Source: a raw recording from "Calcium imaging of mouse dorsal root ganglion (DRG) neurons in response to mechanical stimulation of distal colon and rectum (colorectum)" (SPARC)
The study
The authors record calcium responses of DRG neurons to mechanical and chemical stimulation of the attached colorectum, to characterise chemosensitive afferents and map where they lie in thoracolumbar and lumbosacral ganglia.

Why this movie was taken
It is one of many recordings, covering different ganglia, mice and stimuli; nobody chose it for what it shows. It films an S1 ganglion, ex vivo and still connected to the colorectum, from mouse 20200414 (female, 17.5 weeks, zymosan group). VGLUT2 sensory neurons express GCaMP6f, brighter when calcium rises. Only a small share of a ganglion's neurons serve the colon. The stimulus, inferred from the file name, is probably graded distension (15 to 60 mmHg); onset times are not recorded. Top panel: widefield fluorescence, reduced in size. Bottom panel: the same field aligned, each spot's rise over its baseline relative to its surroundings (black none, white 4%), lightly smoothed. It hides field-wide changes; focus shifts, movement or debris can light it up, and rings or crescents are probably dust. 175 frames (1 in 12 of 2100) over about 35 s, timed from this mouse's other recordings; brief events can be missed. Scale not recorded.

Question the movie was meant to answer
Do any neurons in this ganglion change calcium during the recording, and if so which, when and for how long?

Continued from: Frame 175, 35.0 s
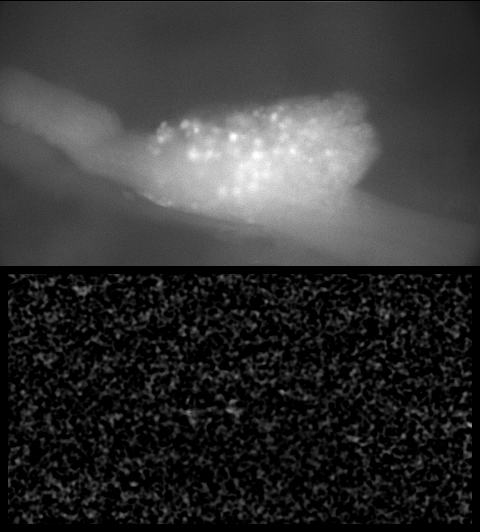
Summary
This S1 ganglion houses sensory somata, a few of which probably serve the colorectum. Stretch would open mechanically gated channels in their endings; spikes reaching the soma would admit calcium and brighten GCaMP6f. No response tied to stretch was resolved. One soma between the bright central group and the far end gave a small, brief transient peaking at 4.8 s, before the tissue moved, probably from spontaneous spikes. Otherwise the ganglion was pulled four times: 6.6 to 11.3 s, 12.9 to 17.9 s, 19.3 to 24.3 s and between 25.7 and 31.0 s. Each pull was larger than the last, with relative shifts of roughly 1, 1.7, 2.4 and 3.7. Weak rises shared by many somata and a trunk patch ended with the first pull and returned more faintly after each release. In the fourth hold many somata fell below baseline while their rims brightened, as defocus would produce. No fifth pull came by 35.0 s. Four 5 s holds match the graded distension used in this kind of preparation, 15, 30, 45 and 60 mmHg (PMC6513768), and another distension recording of this ganglion repeats their timing and sizes. Distension tugging the nerve is the probable cause, although pressure was not recorded.

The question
One soma probably changed calcium: it brightened from about 4.6 to 5.0 s, peaked at 4.8 s roughly 1% above its surroundings, and was back at rest within a second. It is a single small event, so confidence is moderate, and it preceded the first pull by almost 2 s, so it was not a response to it. No neuron shows a convincing change during or after any pull. The weak somatic rises at 0.0 to 6.4, 11.3 to 12.7, 18.1 to 19.1 and 24.5 to 25.5 s were shared with trunk regions lacking visible somata and went with tissue position. Arcs and compact patches at 13.1, 23.9 and 25.9 s follow displacement, and some lie outside the ganglion. The views after release argue against strong responses outlasting the holds. Small, brief, masked or out-of-focus responses remain possible.

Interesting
First, the pulls grow step by step, so the ganglion's position may report graded colorectal load through its nerve. The increase is sure and its link to distension likely. Synchronised pressure and displacement records, then repeating with the nerve anchored, would test it.

Second, the ganglion softens unevenly. In the fourth hold, fine contrast fell by about a third among the lower-middle somata and about a fifth in the upper group, so it may tilt or bend, straining some neurons more than others. I am fairly sure of the uneven blur, less of its meaning. Fast volumetric imaging with a calcium-insensitive reporter would map true strain.

Third, a neuron can fire in this ganglion without stretch, and repeated tugging leaves no visible afterglow. In the other distension recording a different soma flashes several times, beginning before the first pull, so at least some cells are alive and detectable. Spontaneous calcium transients have been imaged in mouse ganglia during inflammatory pain (PMC11017743), but one event here cannot be tied to zymosan. Longer unstimulated recordings in zymosan and saline mice, with retrograde tracing of colonic neurons, would test whether such firing is colonic and sensitised.

